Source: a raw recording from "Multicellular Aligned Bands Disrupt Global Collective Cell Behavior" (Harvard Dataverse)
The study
The authors confine primary pig aortic valve interstitial cells to microcontact-printed circular collagen islands, nominally 400 µm across, on polyacrylamide gels of about 20 kPa, and study how the cells behave as a group. The cell type is inferred from the paper; the files are unlabelled.

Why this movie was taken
It is one of many islands in the untreated series, imaged about daily on culture days 1-4 to follow each island over time. Medium was DMEM with 10% FBS, changed every 48 h according to the paper. Grey is 10x phase contrast, about 1 µm per pixel (inferred); there is one panel and no fluorescent marker. A caspase dye was added before imaging but is not shown. The four frames are at 0.0, 27.5, 50.8 and 80.1 h (culture days 1, 2, 3 and 4); day 1 is about 24 h after seeding. Single cells cannot be followed between frames. The island was relocated and cropped each day, so position, focus and contrast vary; any black margin is outside the camera field. Each frame was divided by its smoothed background, then given one fixed contrast. Island 6-2 should be one of two islands cropped from one camera field, not a second dish.

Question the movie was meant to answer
How do the cells' coverage, shape, orientation and arrangement on a confined circular island compare from day to day?

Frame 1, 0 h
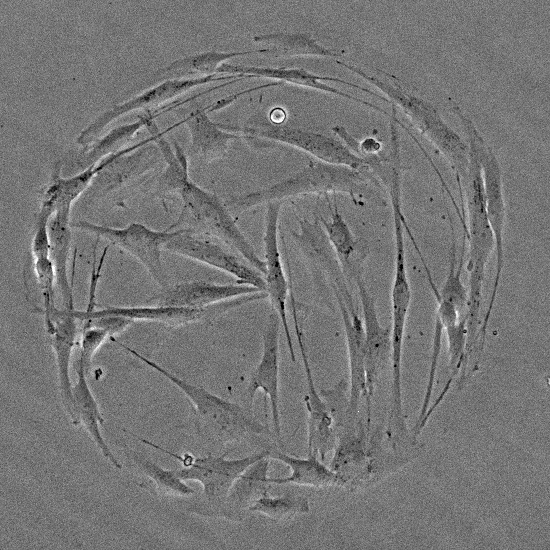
Valve interstitial cells are the fibroblast-like cells that maintain aortic leaflet matrix. They grip collagen through integrins and pull on it with actomyosin, and in other work stiff gels push pig valve cells toward a contractile myofibroblast state (PMC9472021). Here only the printed collagen disc is meant to be adhesive, so the cells can spread and pull on the gel and on one another but should not readily crawl off. The daily images ask how crowding and a curved border organise this group.

About a day after seeding, the cells have attached and spread but have not closed into a sheet; bare collagen separates most of them and makes up roughly a third of the disc inside its edge. Cells at the rim lie along the boundary in overlapping, curved spindles, probably because protrusions find little adhesion beyond it and the cell body lengthens along the edge instead. Interior cells have no common direction: on one side several broad cells taper toward a meeting point near the centre, where they abut a lengthwise spindle, while on the other side long, thin cells run roughly parallel across the disc. The straight, tapered processes suggest cells under tension, though phase contrast shows neither force nor stress fibres. A few small rounded bodies may be dying or poorly attached cells, or debris.

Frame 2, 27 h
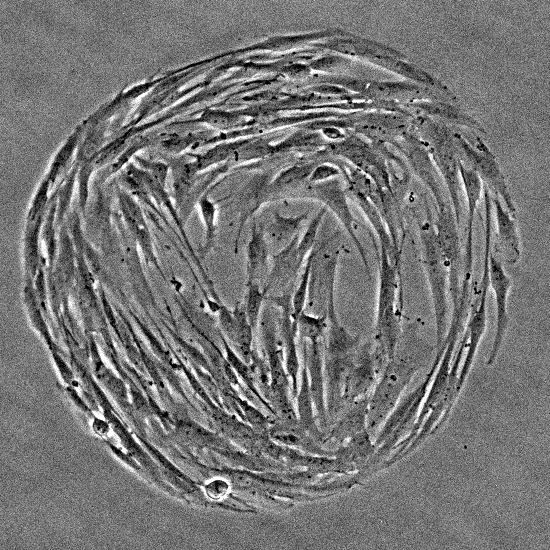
The cells have crowded the island and are now aligning with one another. Far more spindles are packed onto the same disc, most likely because serum drove division; the gel around the disc offers no adhesion, so crawling in is unlikely, though late-settling cells could contribute. The single or few spindles at the rim have become a band several cells deep, running nearly all the way round. This fits border alignment passing inward as elongated neighbours pack side by side.

The interior has not adopted one direction. The cells that tapered to a central meeting point have given way to an oblique parallel bundle, which meets the rim band at a sharp angle, while other cells arch around a sparser, lengthwise core. Such mismatches resemble the orientation defects expected when rod-like cells must follow a circular edge. Gaps persist near the centre, so the layer is not yet closed. One bright, rounded cell at the rim could be dividing or detaching; a single frame cannot say which.

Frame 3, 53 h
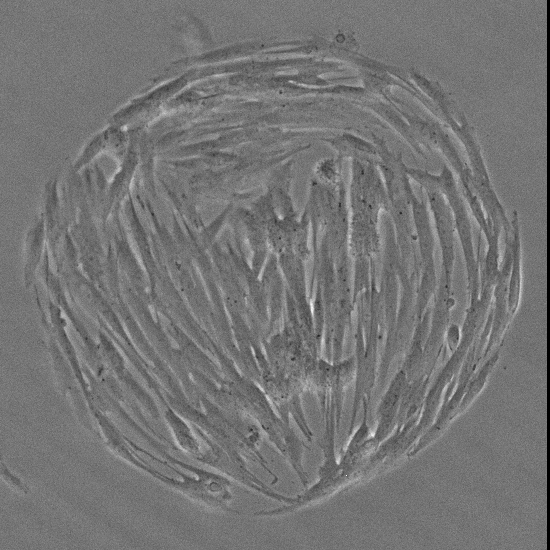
The interior cells have closed most of the central gaps and have tightened their lengthwise order, instead of being drawn into rings by the rim. The sparse core and its surrounding arch have given way to long, near-parallel spindles that grade smoothly into the oblique bundle, which keeps the direction it already had. Division and spreading probably filled the space, after which crowded, elongated neighbours could turn only by aligning with one another. Speckled patches now interrupt the central spindles, perhaps vesicles or overlapping cells. The weaker cell outlines may mean flatter, tighter packing, but contrast and focus also differ between days.

The cells still cannot satisfy both directions everywhere. Along one arc the deep rim band persists, about 100 µm or more deep, and meets the lengthwise cells almost at right angles. At the opposite pole the lengthwise cells converge in a V and reach nearly to the edge, where the band is now much thinner and small gaps remain. Two opposed mismatches, each where the cells' direction makes a half turn, are what theory and earlier cultures show for spindle-shaped cells in a disc (PMC8767198). Here they lie farther apart than the day before, about 320 rather than 230 µm, so the lengthwise domain between them has grown at the border's expense. A smaller misfit remains beside the oblique bundle, so the pattern is not fully settled. One elongated body lies on the gel well outside the disc; it may be a cell that got off the collagen, but its origin was not seen.

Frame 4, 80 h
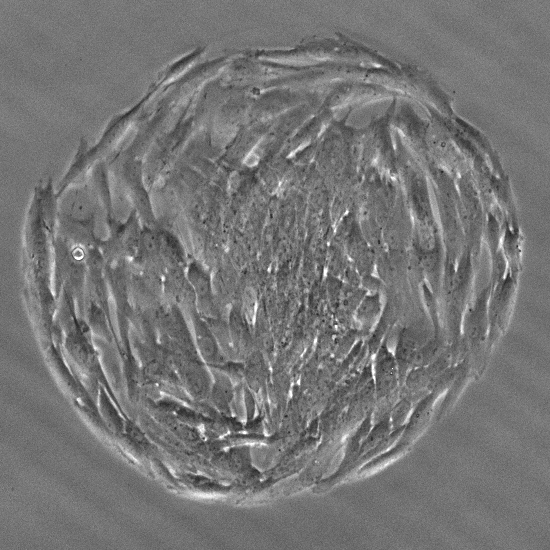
The island's interior keeps its overall lengthwise direction but loses its smoothness. The oblique bundle changes most: its long parallel spindles have largely given way to shorter, broader cells with wavy, closely abutting borders and rounded nuclei, and cells there now share a direction less tightly. Crowding after division may be limiting elongation, though a second cell layer or a change in contractile state would fit too. Coverage has not visibly risen; the layer was already nearly closed. Central streaks still run lengthwise, but the centre is densely granular. Its fine texture has increased while the rim's has not, so a uniform focus change is not enough to explain it; vesicles, matrix or overlapping cells could.

The rim remains the steadiest part, with cells still lying along most of the boundary. At the pole of the V the two sides still converge, but now on a bar of crosswise cells set inside the edge, so the meeting point has moved inward by about 50 µm instead of vanishing. On the opposite side the deep band has thinned to roughly half its depth, with tilted cells and small pale openings, perhaps from local retraction, and lengthwise cells reach closer to that edge. The small misfit beside the oblique bundle has largely gone, leaving mainly the two opposed ones. In myoblast sheets such points can be where a second, crosswise layer starts (PMC10019763), but phase contrast cannot show layering here. One small bright, rounded body could be dying, detached or debris.

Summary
Valve interstitial cells grip collagen and pull on it, so the printed disc sets where they can spread and its border becomes a directional cue. At 0 h, sparse cells curved along the rim while interior spindles pointed in several directions across bare collagen. By 27 h, many more spindles formed a nearly continuous rim band several cells deep. It met an oblique interior bundle at a sharp angle, and gaps remained around a sparse core. Division in serum is the likely source of the added cells, though no division was followed.

By 53 h, most gaps had closed and long interior cells shared a tighter lengthwise order. This order met the deep rim band nearly at right angles on one side and converged in a V at the opposite pole. By 80 h, the interior still ran lengthwise, but less smoothly: the oblique bundle had broken up into shorter, broader, tightly abutting cells and the centre was granular. The V now ended on crosswise cells inside the edge, the opposite band had thinned, and most rim cells still followed the boundary. Crowding probably promoted alignment first and may later have limited elongation.

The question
The movie answers partly. Coverage rose from scattered cells with roughly a third of the disc bare (0 h) to a crowded but incomplete layer (27 h), then a nearly closed one (53 and 80 h) with small pale openings. Cell shape went from isolated spindles and broad, tapered cells to packed, long spindles (27 and 53 h), then shorter, broader cells in much of the island (80 h). Rim orientation persisted throughout. The interior went from mixed (0 h) to increasingly lengthwise (27 and 53 h), and at 80 h kept that overall direction while neighbouring cells matched less smoothly. Three other untreated islands also kept a strong shared interior axis through their last image. Orientation can be measured from the images, but cell number and single-cell shape cannot be measured reliably, and frames are about a day apart with varying focus. Cell movement, force and cause remain unresolved.

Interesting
Local smoothness fell while the overall direction held. Between 53 and 80 h, the oblique bundle's long spindles became shorter, wavy-edged cells, yet the interior as a whole stayed lengthwise. This could mean packing-limited elongation, a second cell layer or a change in contractile state. I am fairly sure of the change, not of its cause. Nuclear counts, confocal stacks and α-smooth muscle actin staining could separate these.

The orientation mismatches moved but did not disappear. Two opposed half-turn points stood about 230 µm apart at 27 h and about 320 µm apart at 53 and 80 h. At the V, the point approached the edge by 53 h and sat about 50 µm farther in at 80 h, while the opposite one moved outward. Two such points are expected for spindle-shaped cells in a disc (PMC8767198). I am moderately confident, from one island. Time-lapse every 10–15 minutes with labelled nuclei and orientation maps would show how cells turn or are replaced.

The centre became granular. Speckled patches at 53 h occupied much of the interior by 80 h, while the rim did not gain fine texture; one sister island did the same and another did not on this measure. Vesicles, stress, matrix deposits or overlapping cells could explain it. My confidence in the cause is low because focus and height may vary across the island. The caspase channel, lysosomal and collagen stains, and confocal stacks at matched focus would distinguish these.

